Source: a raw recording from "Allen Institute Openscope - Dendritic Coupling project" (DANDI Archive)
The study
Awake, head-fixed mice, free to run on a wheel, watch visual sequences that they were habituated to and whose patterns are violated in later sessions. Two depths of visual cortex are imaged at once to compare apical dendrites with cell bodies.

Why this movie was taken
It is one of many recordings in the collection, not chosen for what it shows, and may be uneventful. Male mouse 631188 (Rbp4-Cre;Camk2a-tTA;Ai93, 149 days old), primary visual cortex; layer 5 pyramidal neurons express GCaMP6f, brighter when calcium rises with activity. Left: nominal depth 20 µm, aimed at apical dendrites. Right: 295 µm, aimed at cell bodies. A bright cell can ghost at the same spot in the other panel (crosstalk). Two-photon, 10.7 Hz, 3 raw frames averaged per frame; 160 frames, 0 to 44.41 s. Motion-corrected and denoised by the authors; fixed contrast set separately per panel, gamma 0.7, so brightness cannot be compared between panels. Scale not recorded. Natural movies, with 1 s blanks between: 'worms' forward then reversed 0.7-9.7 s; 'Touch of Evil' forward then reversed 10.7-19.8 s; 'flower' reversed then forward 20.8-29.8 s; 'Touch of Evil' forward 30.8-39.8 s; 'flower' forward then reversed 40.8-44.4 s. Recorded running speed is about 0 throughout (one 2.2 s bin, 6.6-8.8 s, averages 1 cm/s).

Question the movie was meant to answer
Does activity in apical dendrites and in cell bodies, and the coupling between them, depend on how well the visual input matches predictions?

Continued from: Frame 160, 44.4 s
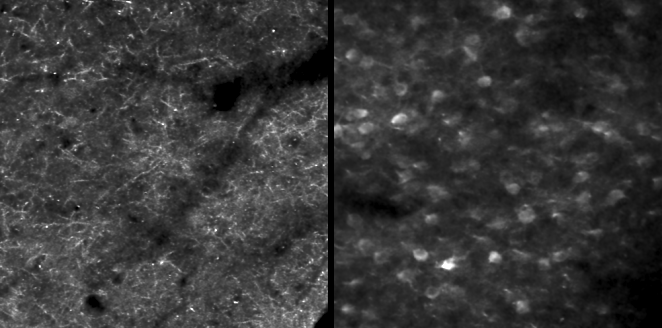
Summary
Layer 5 pyramidal neurons send apical dendrites into layer 1, so GCaMP6f in the two planes samples tuft and somatic calcium, though not demonstrably in the same cells. The network was mostly quiet, broken by brief rounds of activity passing from one group of cells to another. Somata fired singly or in staggered groups during "worms" (0.7–9.7 s), and tuft waves peaked at 5.3 and 7.0 s. "Touch of Evil" brought scattered firing and short rounds near 13.4, 16.2 and 19.0–19.8 s. Around the middle of "flower", a widespread tuft event at 26.0 s was followed by two further groups until 27.4 s. Both compartments fired strongly in the blank at 30.7 s, then fell quiet from about 32.4 to 35 s. A relay ran from 36.3 to 38.3 s. Tufts lit widely at 41.1 s, and a second group with strong somatic partners peaked at 41.9 s. Somatic calcium often outlasted tuft calcium, as in earlier work on these neurons (PMC6974354).

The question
This movie does not answer the question. Reversed playback is the pattern violation, but each direction appears only a few times and the switch moments are inferred. If the halves are equal, both planes were busier in the reversed half of "worms" but in the forward half of "flower", so activity did not follow violation. The compartments can be active together (26.0, 30.7 and 41.9 s) or largely apart: somata without clear tuft events at 11.5 and 44.4 s, tufts with only modest somatic partners at 41.1 s. No branch was traced anatomically to its soma, so this is coincidence, not measured coupling. Widespread tuft activity near both presumed "flower" forward onsets (26.0, 41.1 s) used mostly different dendrites, and in the same mouse three days later comparable onsets brought no widespread tuft event. Visual input may still matter: five days earlier this mouse's somata were nearly silent through 9.9 s of blank screen and fired soon after Gabor patches began. Yet the event at 30.7 s began in a blank. Answering would require matched compartments and many expected and violated trials.

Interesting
1. One soma saturated at 9.8 and 41.9 s, and the same few tuft segments lit both times, clearly at no other time, and not with its weaker rise at 7.5 s. They are probably its tuft, reached only by strong bursts. Two repeats make this likely, not certain; test by tracing the apical dendrite through a volume.

2. The same dendrites recur in different scenes: many lit at 7.0 s ("worms") lit again at 41.1 s ("flower"), and a curved branch at 5.3 s and 29.0 s. A soma saturated at 0.0 s did so again at 37.4 s. These cells may follow internal state or respond broadly. The recurrence is clear, its cause is not; test with repeated movies, long grey screens and pupil tracking.

3. Tuft groups light in succession (19.0–19.8 s, 26.0–27.4 s, 36.3–38.0 s) while recorded running stays near zero. Activity may spread between neurons, or inputs may arrive in sequence. The succession is clear, its mechanism unknown; test with faster imaging, sparse labelling and silencing of feedback axons.

